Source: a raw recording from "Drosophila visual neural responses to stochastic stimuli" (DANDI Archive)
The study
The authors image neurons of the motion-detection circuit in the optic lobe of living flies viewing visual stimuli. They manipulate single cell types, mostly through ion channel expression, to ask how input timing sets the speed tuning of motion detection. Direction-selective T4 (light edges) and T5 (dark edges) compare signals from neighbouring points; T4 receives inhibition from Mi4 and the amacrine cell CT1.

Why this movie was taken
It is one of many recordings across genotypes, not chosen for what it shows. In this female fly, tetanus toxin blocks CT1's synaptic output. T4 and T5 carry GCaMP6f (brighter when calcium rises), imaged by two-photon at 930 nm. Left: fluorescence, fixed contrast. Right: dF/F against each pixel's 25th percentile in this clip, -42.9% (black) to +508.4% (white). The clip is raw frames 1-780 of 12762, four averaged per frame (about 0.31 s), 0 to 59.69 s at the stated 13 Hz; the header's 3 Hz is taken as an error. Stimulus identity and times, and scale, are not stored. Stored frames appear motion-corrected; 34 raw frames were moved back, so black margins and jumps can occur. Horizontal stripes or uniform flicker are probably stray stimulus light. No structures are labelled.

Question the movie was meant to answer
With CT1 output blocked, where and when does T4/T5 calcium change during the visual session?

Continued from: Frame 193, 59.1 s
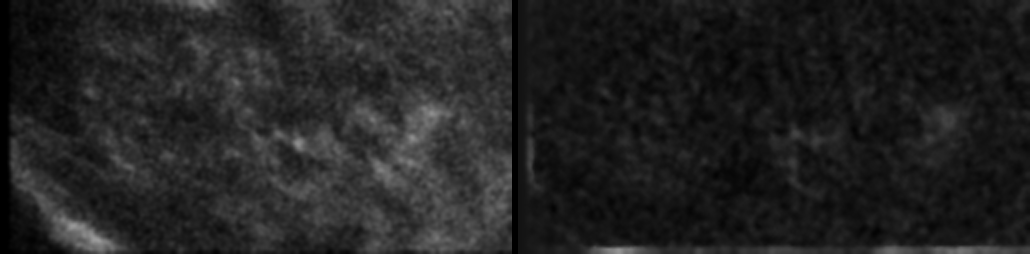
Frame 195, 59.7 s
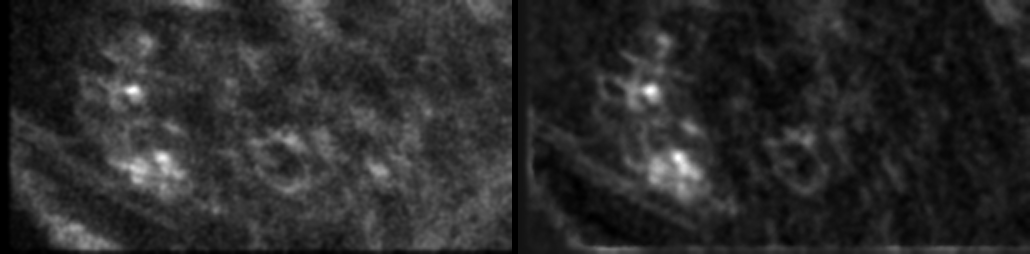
A third strong T4/T5 response on the corner-tissue side begins as the clip ends, recruiting neurites within about 0.6 s. By 59.4 s a lower cluster rises from rest to about 160% above its low level in both fluorescence and dF/F, with weaker signal in the neurites above it and thin processes beside it. By 59.7 s the cluster reaches about 270% in several puncta, and a compact upper site, probably a terminal, reaches about 210% beside a small loop. Neighbouring neurons were probably depolarised in quick succession, opening their calcium channels.

The central ring strengthens modestly while the far group fades. The tissue shifts slightly sideways at 59.7 s, which sharpens outlines in dF/F, but the rises persist when sites are followed through the shift and the corner tissue stays at rest. The arrangement and starting place resemble those at 9.2 to 10.2 s, about 50 s earlier, making the earlier ring more credible as a real neurite structure. Another CT1-blocked fly also starts a new response on its own border side at about 59 s, so a repeating visual sequence is likely, although its times are not stored. With CT1 output blocked, strong regional responses still recur; this one's decline is not recorded.

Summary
T4 and T5 compare light signals from neighbouring points; depolarisation admits calcium, which GCaMP6f reports until pumps and exchangers clear it. CT1 normally supplies inhibition, but tetanus toxin blocks its output here. A strong opening response, mostly away from the corner tissue, peaked at 0.6 to 0.9 s and settled by 8 s. Neurites on the corner-tissue side then responded from 9.2 s, and activity advanced away from that tissue until about 12 s; after a partial fall a weak plateau held until about 16.7 s. A faint advance in the same sense passed at 22.8 to 28.3 s. A hooked process lit up from 32.9 s, and a second regional response began in deeper neurites at 35.1 s and moved toward the corner tissue by 36.3 s, fading by about 41 s except at the upper border. A central group stayed raised from about 43 to 53 s; an arch, the central group and the corner tissue flared together at 51.4 s. A third response began on the corner-tissue side at 59.4 s. Between these events most neuropil stayed near baseline.

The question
The movie largely shows where and when calcium changed: at 0.3 to 1.5 s away from the corner tissue, on the corner-tissue side at 9.2 to 14.8 s, 33 to 39 s and 59.4 to 59.7 s, and in the central column at 51.4 to 52.6 s, with weaker activity at 22.8 to 30 s and from 41.5 s. The 0.6, 9.8, 11.7, 36.3, 51.7 and 59.7 s frames show the strongest activity; 21.2 and 32.0 s show near silence. Stimulus times are not stored, but four other flies of this dataset, including two genetic controls, are active in overlapping windows near 11 to 14 s and 33 to 36 s, so these two responses are probably visual. Displacement or focal change makes details uncertain at 0.0, 7.1 to 7.7, 9.8 to 12.0, 22.2 to 22.5 and 24.9 to 25.2 s, but not at the later events. The movie cannot separate T4 from T5 or identify layers. Sweeping responses also occur in a control, so CT1 block does not create them; how it alters their size, tuning or decay remains unmeasured.

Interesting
First, the sweep away from the corner tissue at 9.2 to 12 s reverses at 35 to 36.3 s, and a second CT1-blocked fly shows the same pair of opposite sweeps. Edges moving in opposite directions across a retinotopic array would do this. The order is fairly secure; the stimulus is inferred. Aligning all 12,762 raw frames to a stimulus log would test it.

Second, the central partial ring holds raised calcium for about ten seconds, falls to rest, and returns in similar shape. It could be terminals sharing sustained input, a looping neurite, or a cell body whose nucleus excludes indicator. The calcium change is moderately secure, the structure is not. Volumetric imaging with a calcium-insensitive red marker would identify it.

Third, the flare at 51.4 s was nearly synchronous along the central column and in the corner tissue, and three of the four other flies lack a matching peak. It could be a flash seen by this group alone, an edge lying along the column, or an internal or movement-related event; confidence is low. Recording the fly's movements and presenting flashes and edges, with and without CT1 block, would separate these.

